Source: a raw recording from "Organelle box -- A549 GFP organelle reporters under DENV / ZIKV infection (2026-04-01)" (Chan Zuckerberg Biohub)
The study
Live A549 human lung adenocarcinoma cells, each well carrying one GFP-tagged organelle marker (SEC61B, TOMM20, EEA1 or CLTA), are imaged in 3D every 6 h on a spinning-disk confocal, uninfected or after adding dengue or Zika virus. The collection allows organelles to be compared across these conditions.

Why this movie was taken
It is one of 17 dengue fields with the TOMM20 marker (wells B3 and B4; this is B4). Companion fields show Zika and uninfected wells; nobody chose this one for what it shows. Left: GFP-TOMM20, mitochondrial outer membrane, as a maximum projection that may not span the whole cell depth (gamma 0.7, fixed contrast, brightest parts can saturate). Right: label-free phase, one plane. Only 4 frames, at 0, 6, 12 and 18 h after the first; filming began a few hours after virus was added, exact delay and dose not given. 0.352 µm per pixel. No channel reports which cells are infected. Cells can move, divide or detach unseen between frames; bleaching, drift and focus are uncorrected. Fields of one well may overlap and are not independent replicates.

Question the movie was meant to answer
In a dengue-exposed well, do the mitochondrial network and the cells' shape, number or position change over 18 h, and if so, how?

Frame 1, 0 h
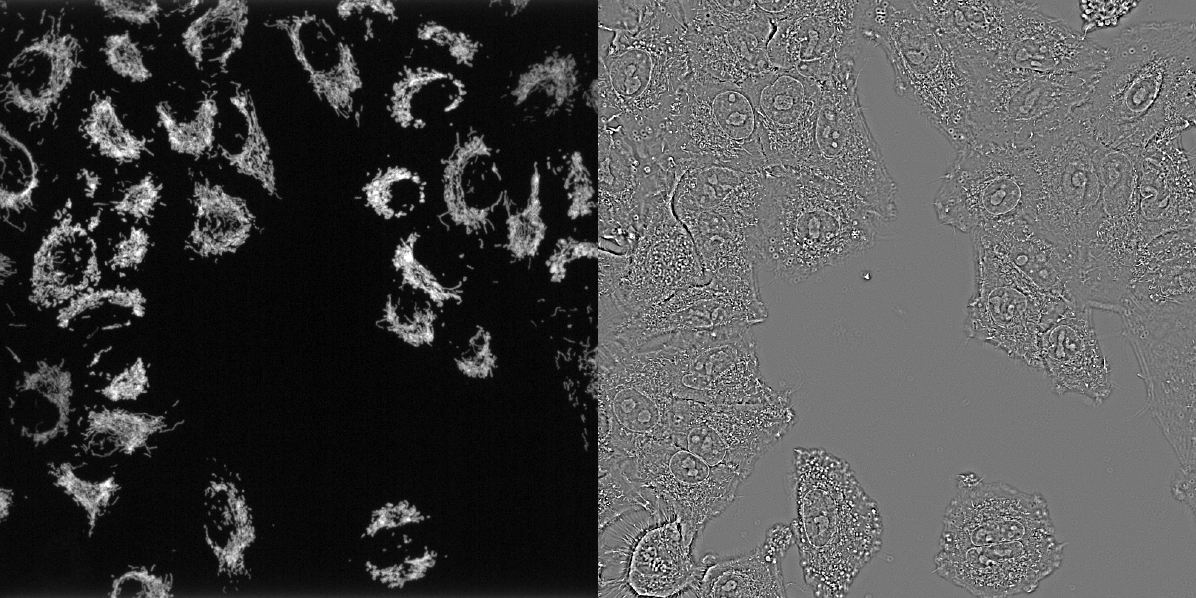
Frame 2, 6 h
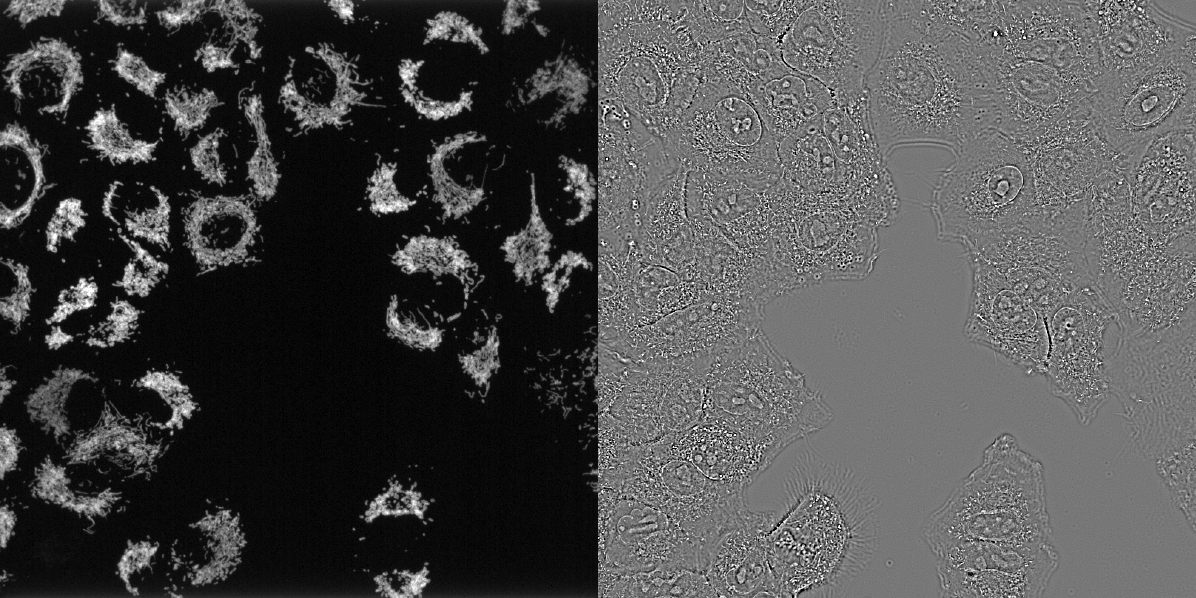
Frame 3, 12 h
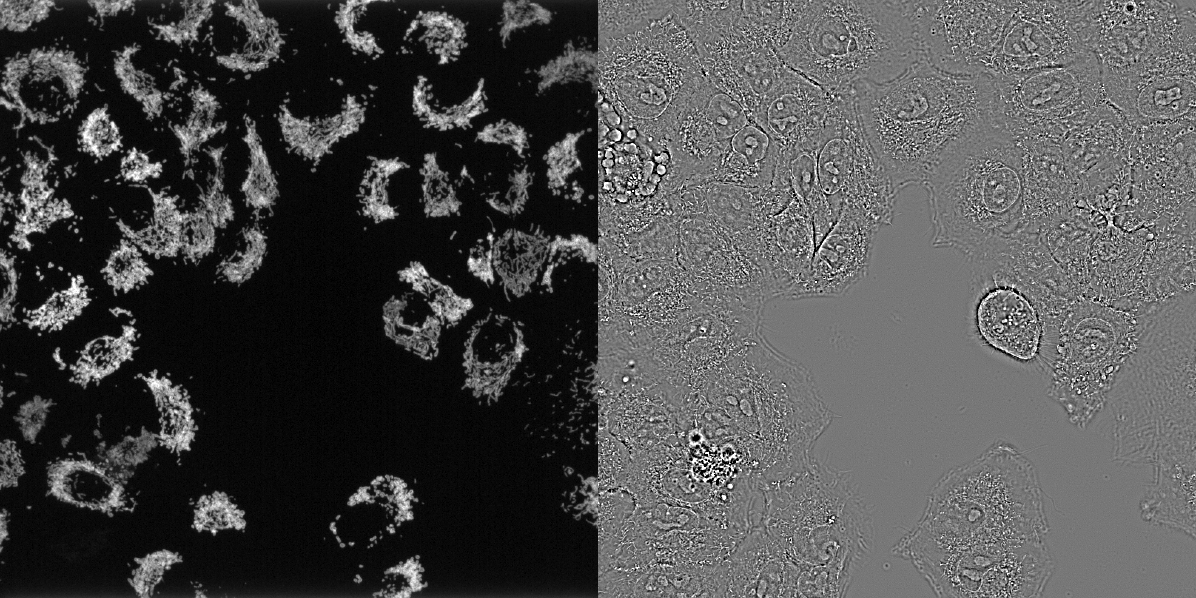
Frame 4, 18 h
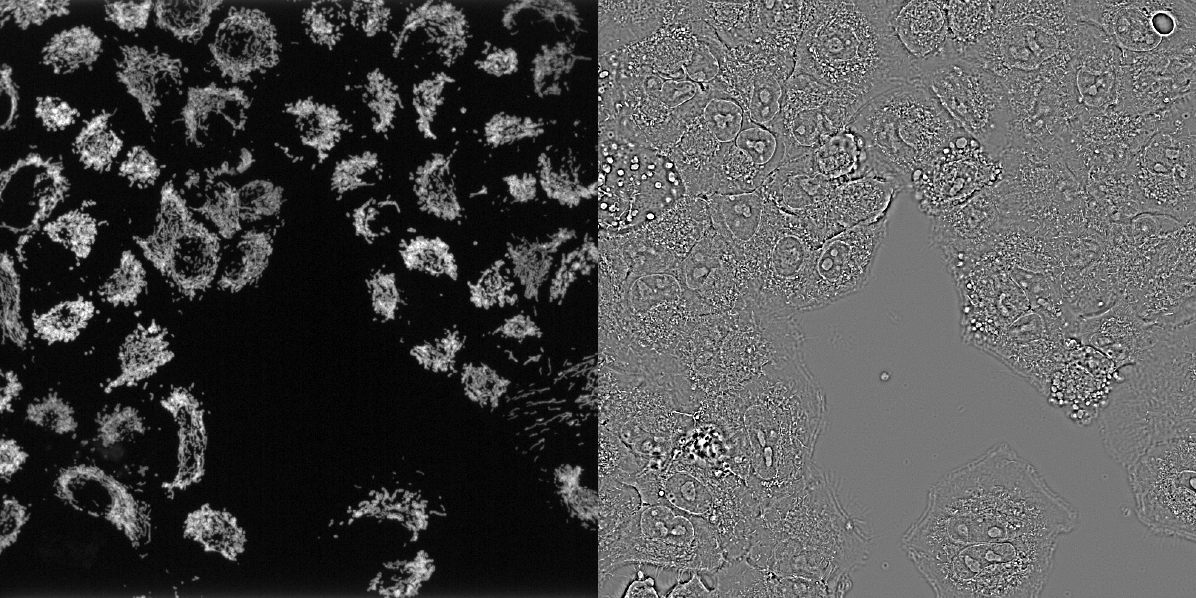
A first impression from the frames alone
A vesicle-packed cell is later bordered by a continuous ring of tubular mitochondria. Frames show: at 12 h this cell, or cell remnant, is packed with large refractile vesicles and its TOMM20 lies in short clumps among and beside them. At 18 h the vesicles are spread over a broad area, and a thin ring of mitochondria, including connected tubules, borders it. Established: dying cells usually keep fragmented or collapsed mitochondria. Inference: the cell may be living with massive vacuolation (endolysosomal swelling, macropinocytosis, methuosis-like vacuoles or lipid storage) that pushes mitochondria outward, and its network may have reassembled. A similar TOMM20 ring stood nearby at 0 and 6 h, so the ring may be older than the vesicles, or belong to a neighbour lying over or under them.

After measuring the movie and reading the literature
Bubbling cell probably settles, mitochondria still ringed
One cell crowded with bubbles at 12 h is probably the same cell that lies flatter at 18 h with a ring of mitochondria, and because one pair of cells in a virus-free well carries similar bubbles and networked mitochondria, ordinary surface blebbing is the likeliest reading, although two overlapping cells cannot be ruled out.

The deciding tests could not be run: no depth stack, no frames between the 6 h steps, no death, membrane or infection marker. This is one event, cut by the field edge.

Seen: at 12 h a compact body is rimmed by bright spheres, and 17 of 22 have little TOMM20. At 18 h smaller-looking, separate spheres are scattered over a smooth dome, 16 of 23 with little TOMM20, and a band of mitochondria with tubules is present.

The spatial claim needs changing. The ring does not border the bubbles. They lie inside, on and outside it at three thresholds (3/4/6, 4/5/8, 6/8/9), which does not differ from even scatter over the visible cell (p = 0.40-0.63; small numbers, hand-drawn outline). That gives no support to vacuoles pushing mitochondria outward. It fits spheres on a cell's surface, but also debris lying over a cell. Nor is the ring new: one with an opening about 21 µm high stood at this edge at 6 h, against 22.5 µm at 18 h. It is missing only at 12 h.

In one of two uninfected fields, one closely apposed pair carries similar spheres, some protruding into bare medium, and has networked mitochondria at 12 and 18 h. Sphere contrast and core size are similar to the target's. One dengue companion field has a comparable pair. The full sequence repeats in 0 of 5 movies. The uninfected pair shows that bubbles and networked mitochondria can coexist without virus; it does not measure whether dengue changes the frequency. An unreliable detector found more bubble clusters in dengue fields (6, including the target) than uninfected ones (1), which I report but do not use.

Inferred: a large cell rounded or retracted, blebbed and flattened again (about 55%). The main rival is two overlapping cells (about 30%). Intracellular vacuoles or lipid (10%) and recovery from apoptosis (4%) remain possible; bright phase contrast does not exclude lipid. Against my reading: some spheres overlie TOMM20, no nucleus is seen in the ring, and the uninfected pair still has beads at 18 h.

The maximum projection could by itself put a ring from one depth together with bubbles from another, since phase is a single plane; that is exactly the overlap rival. Drift, saturation and dimming do not explain the images.

The record has no results or paper. Blebs in spreading and dividing cells are established, as is recovery after blebbing. Dengue impairs mitochondrial fusion in A549; this cell does not test that. Score low.

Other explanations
1. Two cells: a blebbing or dying cell or its debris over or beside a large ring-bearing cell that shifted off and back on field. About 30%. For: ring seen at 0 and 6 h before bubbles; the field edge hides movement; a dead-looking remnant lies among cells at the bottom left; even scatter of bubbles over the ring also fits overlap. Against: bubbles and ring lie within one domed outline at 18 h.
2. Living cell with intracellular vacuoles or lipid pushing mitochondria outward. About 10%. For: spheres lie within the outline and lipid would also be bright in phase. Against: no concentration inside the ring; the ring pre-exists the spheres.
3. Partial apoptosis with recovery (anastasis), perhaps infection-linked. About 4%. For: blebbing then recovery would look like this. Against: no evidence of caspase activity, membrane permeabilisation or infection.
4. Drift, saturation or focus artefact. About 1% (a check against).

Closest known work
Nearest opened: PMC6391022 states that blebs occur in migration, cytokinesis, cell spreading and apoptosis. Same: blebbing in living cells is ordinary. Differs: zebrafish germ cells, no mitochondria. Nothing of general interest is left as new beyond this one sequence.
PMC6170572 (opened): anastasis review; cells with fragmented mitochondria and blebs recover. Same: blebs then recovery. Differs: a defined toxic stimulus and death reporters.
PMC4696832 (opened): dengue impairs mitochondrial fusion by cleaving mitofusins in A549. Same: cell line, virus. Differs: no bubbles or ring; infection of our cell is unknown.
PMC9267113 (opened): methuosis-type vacuoles in A549 after jaspine B. Same: cell line, large vacuoles. Differs: drug; vacuoles shown with dyes.
PMC7614879 (not opened, title and abstract): rounding and respreading at mitosis; related topic only.

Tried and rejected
First bubble-versus-ring count (inside 0, on 5, outside 12) rejected because the edge-cut ring was not filled; redone in a check. An automated cluster detector finds the target at 12 and 18 h and the uninfected pair at 0 h but misses that pair at 12 and 18 h, where it is plain by eye, so it was not used for frequencies. Its clusters were 6 in the dengue fields and 1 in the uninfected ones, including the target; 0 in Zika. That direction would favour a dengue link, but the detector is unreliable and fields differ in number and focus. Phase polarity matches outward blebs but cannot exclude lipid and is confounded by dark halos. Polar profiles at 0 and 12 h have no clean ring, so only 6 and 18 h are compared. Searches gave no direct match.

